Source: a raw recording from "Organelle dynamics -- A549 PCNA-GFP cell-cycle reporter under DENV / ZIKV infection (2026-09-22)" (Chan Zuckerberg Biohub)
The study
Live A549 human lung adenocarcinoma cells, endogenously tagged with PCNA-GFP (a cell-cycle reporter of S-phase DNA replication foci), were left uninfected (well C2) or infected at MOI 5 with dengue (C3) or Zika virus (C4). They were imaged in 3D on the mantis correlative label-free and light-sheet microscope, with 28 fields per condition and 70,000 cells seeded per well.

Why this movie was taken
It is one field from the dengue well, part of a collection for comparing infected and uninfected cells; it was not chosen for what it shows and may be uneventful. Left: PCNA fluorescence (white), a projection that may not span the cells' whole depth, reduced in size, gamma 0.55, fixed contrast; the brightest parts can saturate. Right: label-free phase of the same field, one plane. 91 frames, 30 min apart, from 3 to 48 h after infection; virus was added before filming. 0.227 µm per pixel. No channel reports which cells are infected. Bleaching, drift and focus are uncorrected. Fields of one well can overlap, so they are not independent replicates. Machine-predicted channels are not shown.

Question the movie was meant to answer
How, if at all, do the PCNA signal, cell division, and cell shape and number change over time in a culture exposed to dengue virus?

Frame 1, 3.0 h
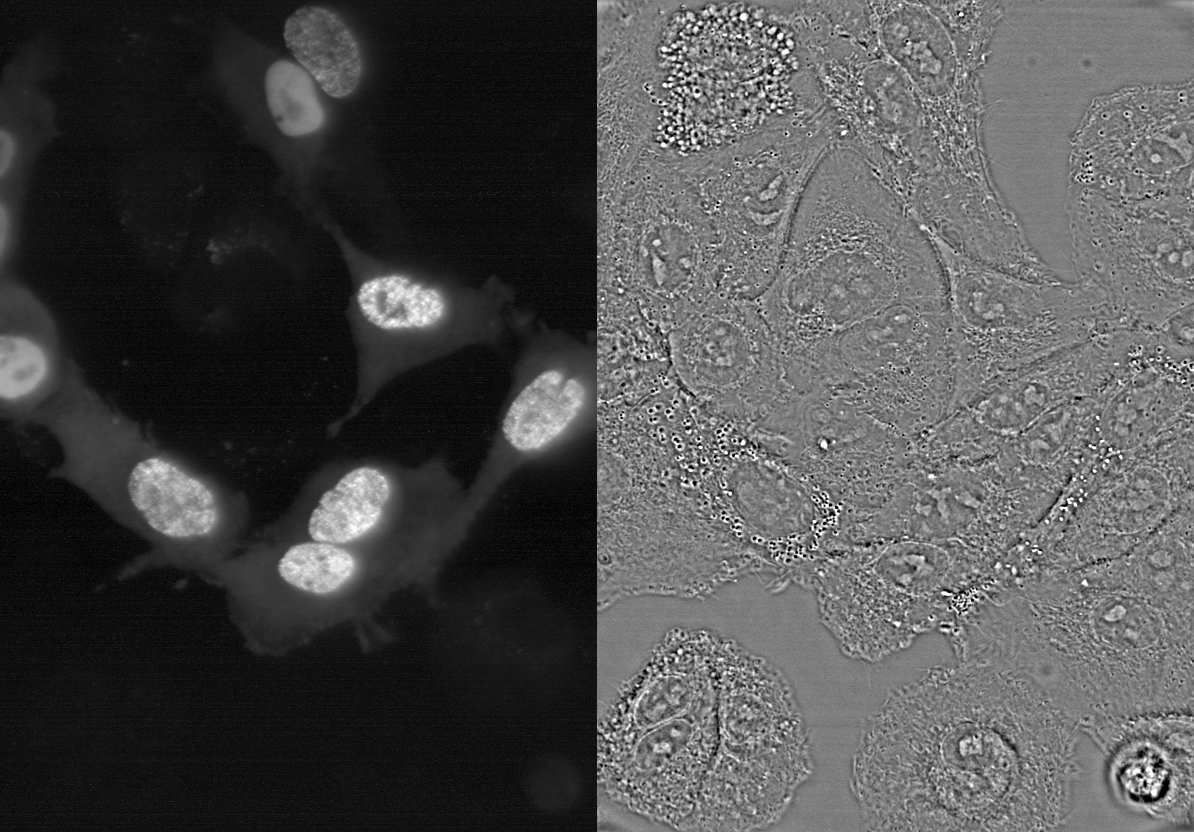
PCNA is the sliding clamp that encircles DNA and holds polymerase at replication forks, so the tagged protein reports where and when a nucleus copies its genome. It is diffuse in G1 and G2, gathers into foci in S phase, and spreads through the cell when the nuclear envelope breaks down in mitosis. Dengue enters by endocytosis and copies its RNA on remodelled ER membranes. The experiment asks whether that cytoplasmic takeover alters cycling, shape or survival.

At 3 h, the A549 cells form a spread, patchy epithelial sheet with open space to grow into. Several bright nuclei have granular PCNA with nucleoli excluded, which fits active S phase, whereas one near the top is smoother and probably in G1 or G2; its dimmer, speckled neighbour may also be replicating. Many cells visible in phase have little or no PCNA signal, so the reporter follows only a subset of the culture.

Most cells are flat with clear nucleoli, but one is packed with refractile granules, another has vesicles or lipid droplets around its nucleus, and one is rounded and dense, either dividing or dying. This early, these differences are probably pre-existing rather than viral, and nothing here identifies infected cells.

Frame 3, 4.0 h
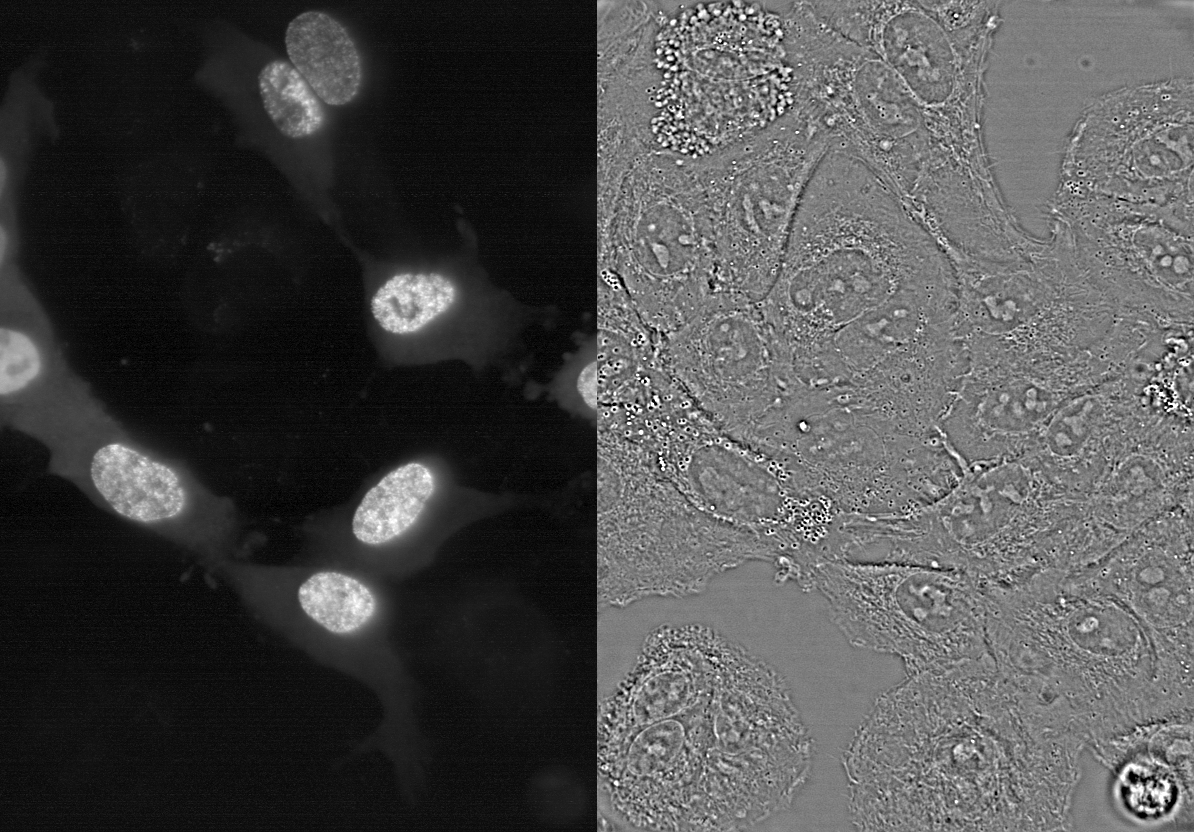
One PCNA-tagged cell has just entered S phase. The smooth nucleus near the top has gathered its diffuse PCNA into bright foci by 3.5 h and keeps them at 4 h, so it was most likely in late G1, which settles the G1-or-G2 question left open earlier. Loading of clamps at newly fired origins would produce this switch within half an hour. The other granular nuclei stay granular, as expected for an S phase lasting many hours, and none divides.

The tagged cells are also crawling. Two touching nuclei separate as the lower cell extends a long process across its neighbour's territory, while the vesicle-laden cell moves off, its vesicles bunching behind the nucleus. The cell at the far edge pulls in its long tail and becomes compact and blebbed as it leaves view; retraction or early distress could explain this.

The dense round cell has not divided, slightly favouring death over mitosis. None of this can yet be attributed to dengue.

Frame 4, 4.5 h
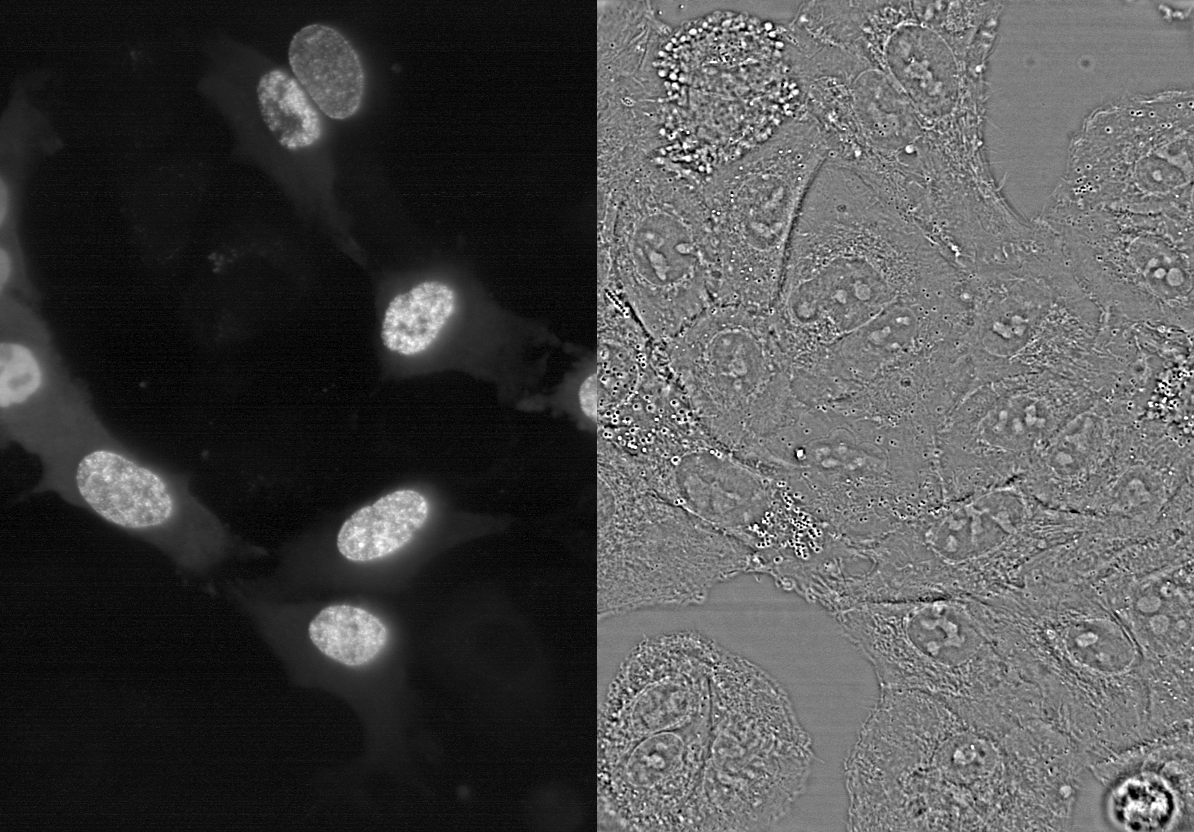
The cell cycle does not visibly advance over this half hour, because replication runs for hours. The tagged nuclei that were granular remain granular, with nucleoli still excluded, which fits continued S phase. At the left edge, a nucleus keeps smooth PCNA with clear nucleolar gaps, so it is probably in G1 or G2. None of the tagged cells enters mitosis.

The change is in motility. The vesicle-laden cell keeps moving away from its lower neighbour, whose nucleus shifts the opposite way. Their meeting point thins to ragged tips, probably contact retraction as adhesions release. The cell between them and the upper sheet turns its elongated nucleus, most likely because the cytoskeleton is pulling on it as the cell repositions.

The dense round cell still shows no division after 1.5 h, further favouring a dying or detached cell over normal mitosis. The compact edge cell persists, so its blebbing has not yet become visible disintegration. Nothing here can be assigned to dengue.

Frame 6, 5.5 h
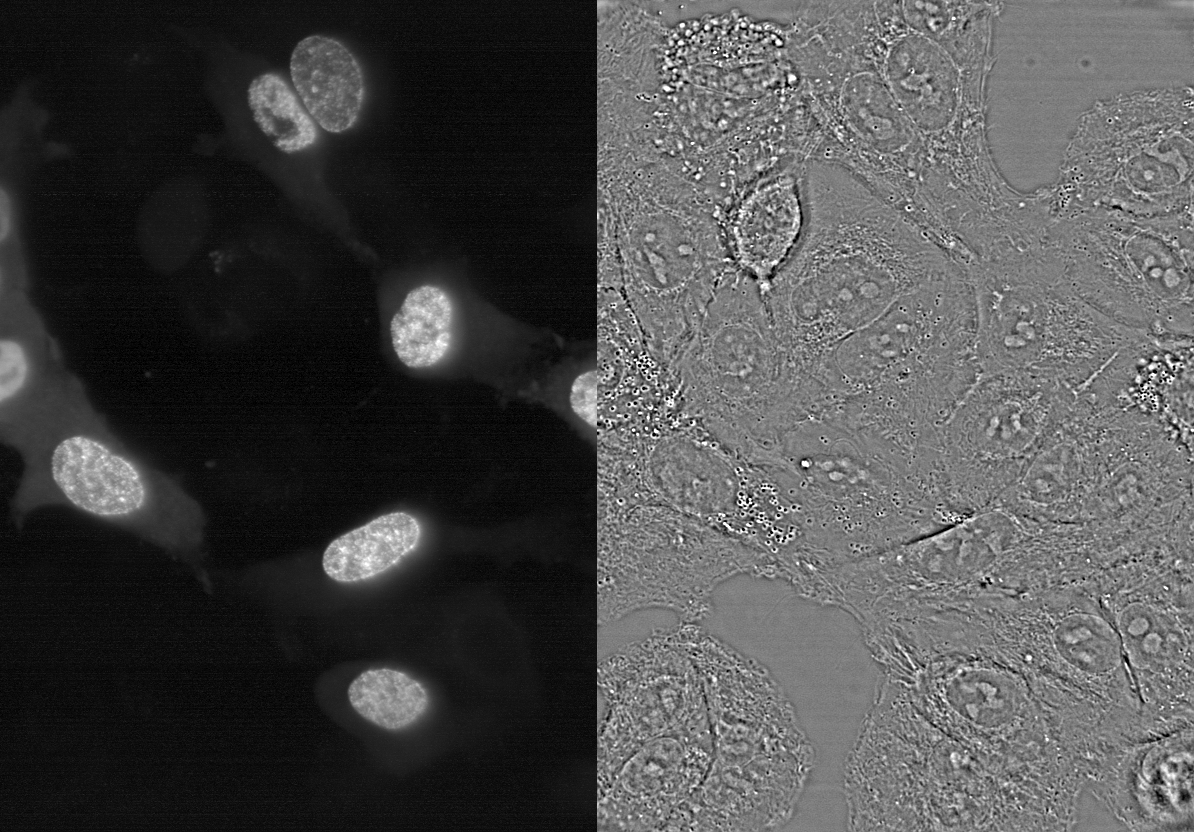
The tagged cells remain in S phase, but their replication patterns may be maturing. By 5.5 h, the elongated lower-central nucleus has PCNA dots along its rim and the dim top nucleus has fewer, larger foci. In other mammalian cells, peripheral and then coarse foci mark mid to late S phase, though a focus shift could contribute here.

The lower tagged cell completes its separation from the vesicle-laden cell: it pulls in its long process, its nucleus travels away and its body becomes compact. That fits adhesion release and rear contraction during migration, with no sign of death.

The most abrupt change is in a very weakly tagged cell beside the granule-packed one. Still flat at 5 h, it has contracted into a thick, refractile spindle by 5.5 h, and its faint oval signal becomes visible. Mitotic rounding is plausible, but detachment or stress contraction is equally open. The granule-packed cell meanwhile flattens, its granules thinning toward this neighbour, probably as it respreads. Neither change can be assigned to dengue.

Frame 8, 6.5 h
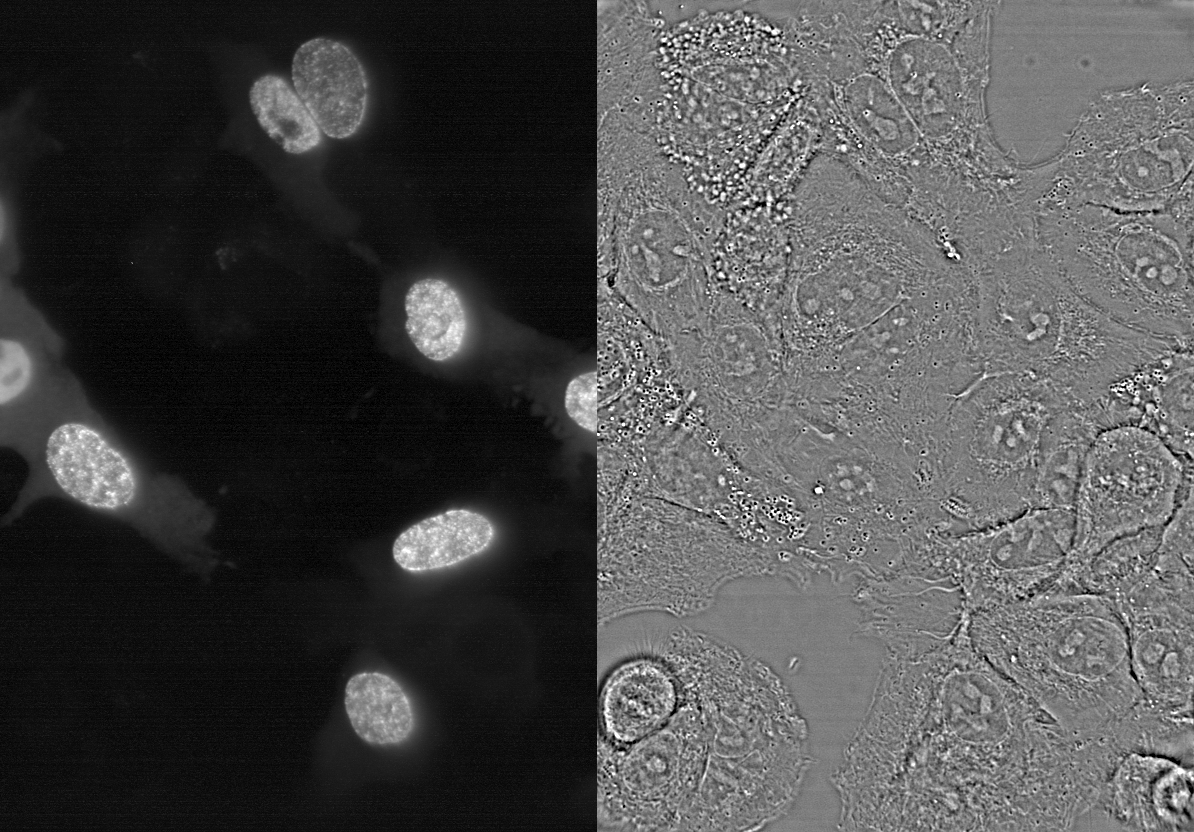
The weakly tagged cell that contracted at 5.5 h was in mitosis. By 6 h two small, blebbing daughters lie end to end in its place, and by 6.5 h they are flattening beside the granule-packed cell. This settles the earlier choice between mitotic rounding and detachment or stress. Since the cell was flat at 5 h, it rounded up and divided within about an hour, so mitosis and cytokinesis worked normally here. The blebs probably reflect cortical contraction before adhesions re-form.

Two more cells without evident PCNA signal have rounded since 6 h: one in the sheet on the right and one in the lower-left island. Both are probably entering mitosis, though daughters must confirm it.

Among the tagged cells, S phase advances. The left nucleus resolves into coarser, more separate foci, and the elongated nucleus keeps its dotted rim, supporting mid-S progression. The lowest tagged cell extends a thin process at 6 h and withdraws it by 6.5 h, as in exploratory migration. Cycling continues after dengue exposure, but these cells' infection status is unknown.

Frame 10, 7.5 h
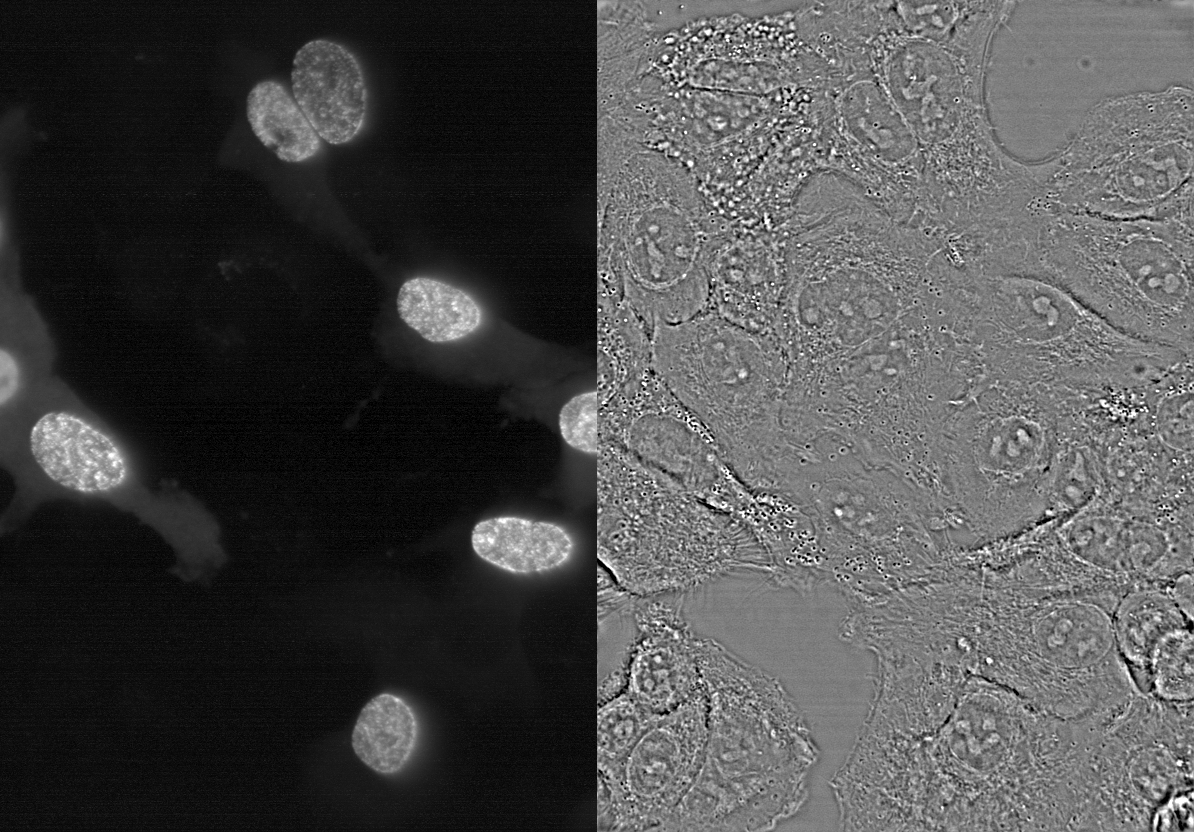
The culture keeps dividing, and both cells that had rounded at 6.5 h were in mitosis. The lower-left island cell has become two round daughters by 7 h, and by 7.5 h both have visible nuclei and are flattening against their neighbours. The rounded cell in the right-hand sheet is also replaced by 7 h, by two smaller cells meeting at a curved boundary, and they respread by 7.5 h. In the lower right, another cell that was flat at 6.5 h becomes two adjoining round cells by 7.5 h, probably a third division.

Among the tagged cells, S phase continues. The elongated nucleus keeps its PCNA rim and gains a bright cluster at its trailing end as its cell advances into the right-hand sheet. The lowest nucleus now also shows a rim, suggesting mid-S replication near the nuclear envelope. The central nucleus turns progressively, probably under cytoskeletal pull.

No block to replication or division is visible, but infection status remains unknown.

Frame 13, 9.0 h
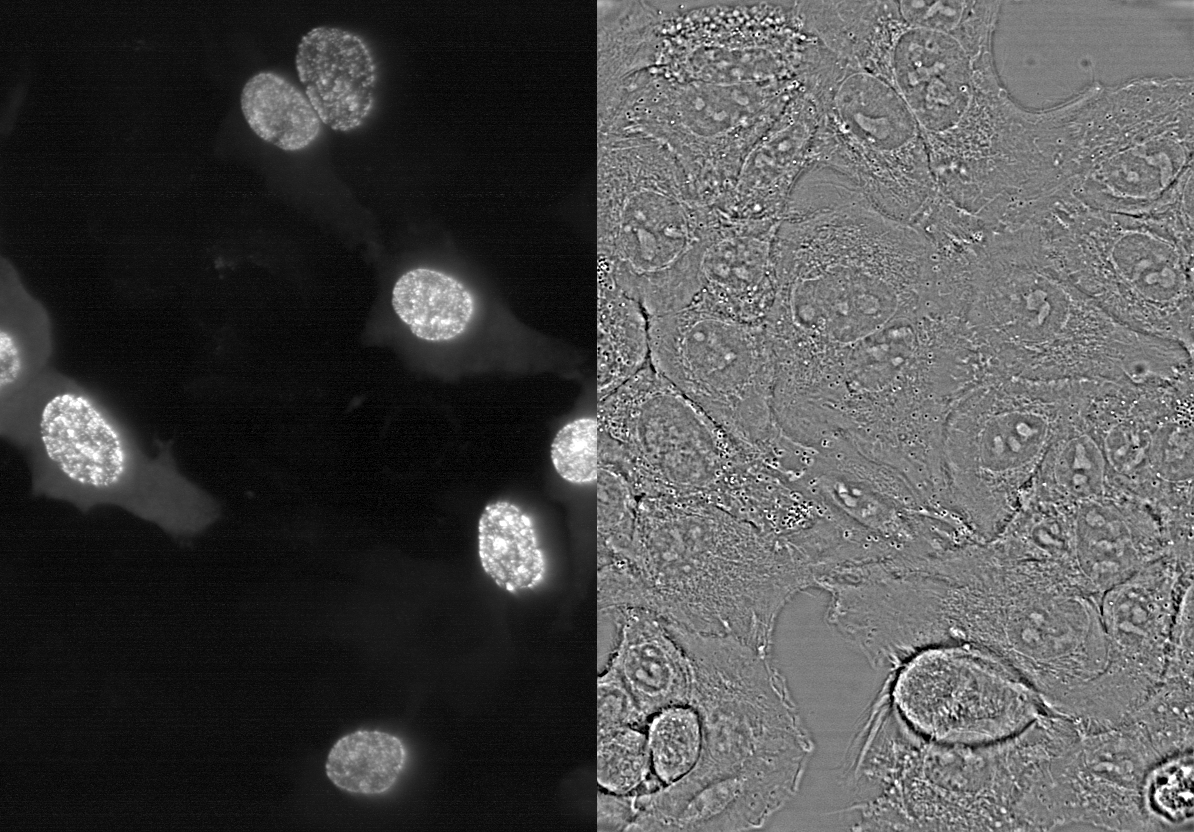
The left-edge nucleus appears to have entered S phase: its smooth PCNA breaks into foci by 8 h and they persist at 9 h. It was therefore most likely in late G1, not G2, at 7.5 h. The elongated nucleus and the left nucleus both gather brighter, coarser foci. In the elongated nucleus, large clusters now join the rim, suggesting mid S moving toward late S, when heterochromatin is copied, though a focus shift may add brightness. It also turns by roughly a right angle, probably pulled by its cytoskeleton.

Mitosis continues in untagged cells. In the lower-left island, a cell still flat at 8 h rounds by 8.5 h and is two daughters by 9 h. The adjoining round pair on the right flattens with visible nuclei, strengthening the case for division. Beside the lowest tagged nucleus, a large cell contracts between 8.5 and 9 h, leaving retraction fibres. It is probably entering mitosis and may be displacing its tagged neighbour.

Replication and division persist; infection status remains unknown.

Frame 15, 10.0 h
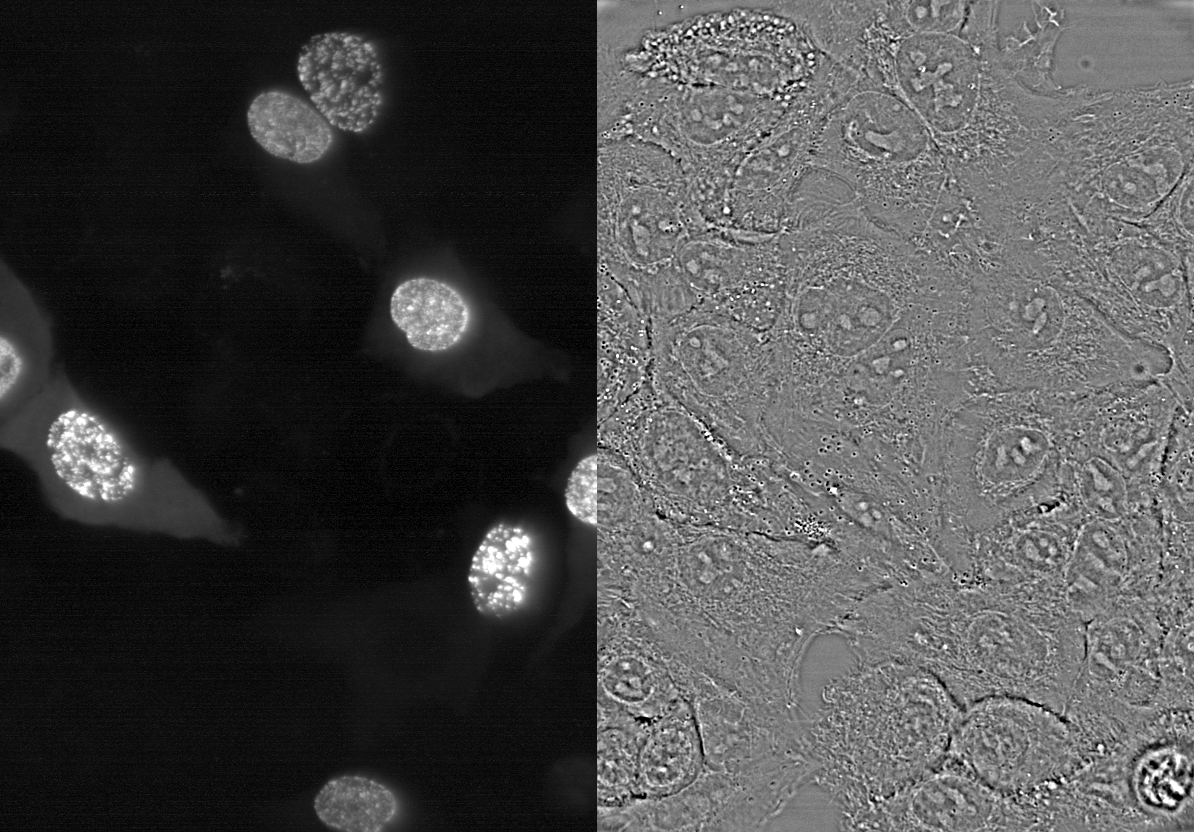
Late-S replication now looks clear in the elongated tagged nucleus. Its PCNA collects into large, bright clusters by 10 h while the nucleoplasm between them darkens, which a simple brightness increase would not explain. The left nucleus and the larger one of the top pair coarsen in the same direction. Clamps are probably concentrating on late-replicating heterochromatin as earlier replication sites finish; the smaller top nucleus stays finely granular.

The large contracted cell was in mitosis. It is rounder at 9.5 h, and by 10 h two broad cells with visible nuclei straddle its former position. One daughter spreads into the neighbouring gap, while another thin cell margin advances into the upper opening. The newest island daughters also flatten.

The granule-packed cell contracts by 10 h, but whether for division or through stress is unclear. A dense, coarse-textured round cell at the lower edge stays undivided, possibly dying. Cycling clearly continues, with no assignable dengue effect.

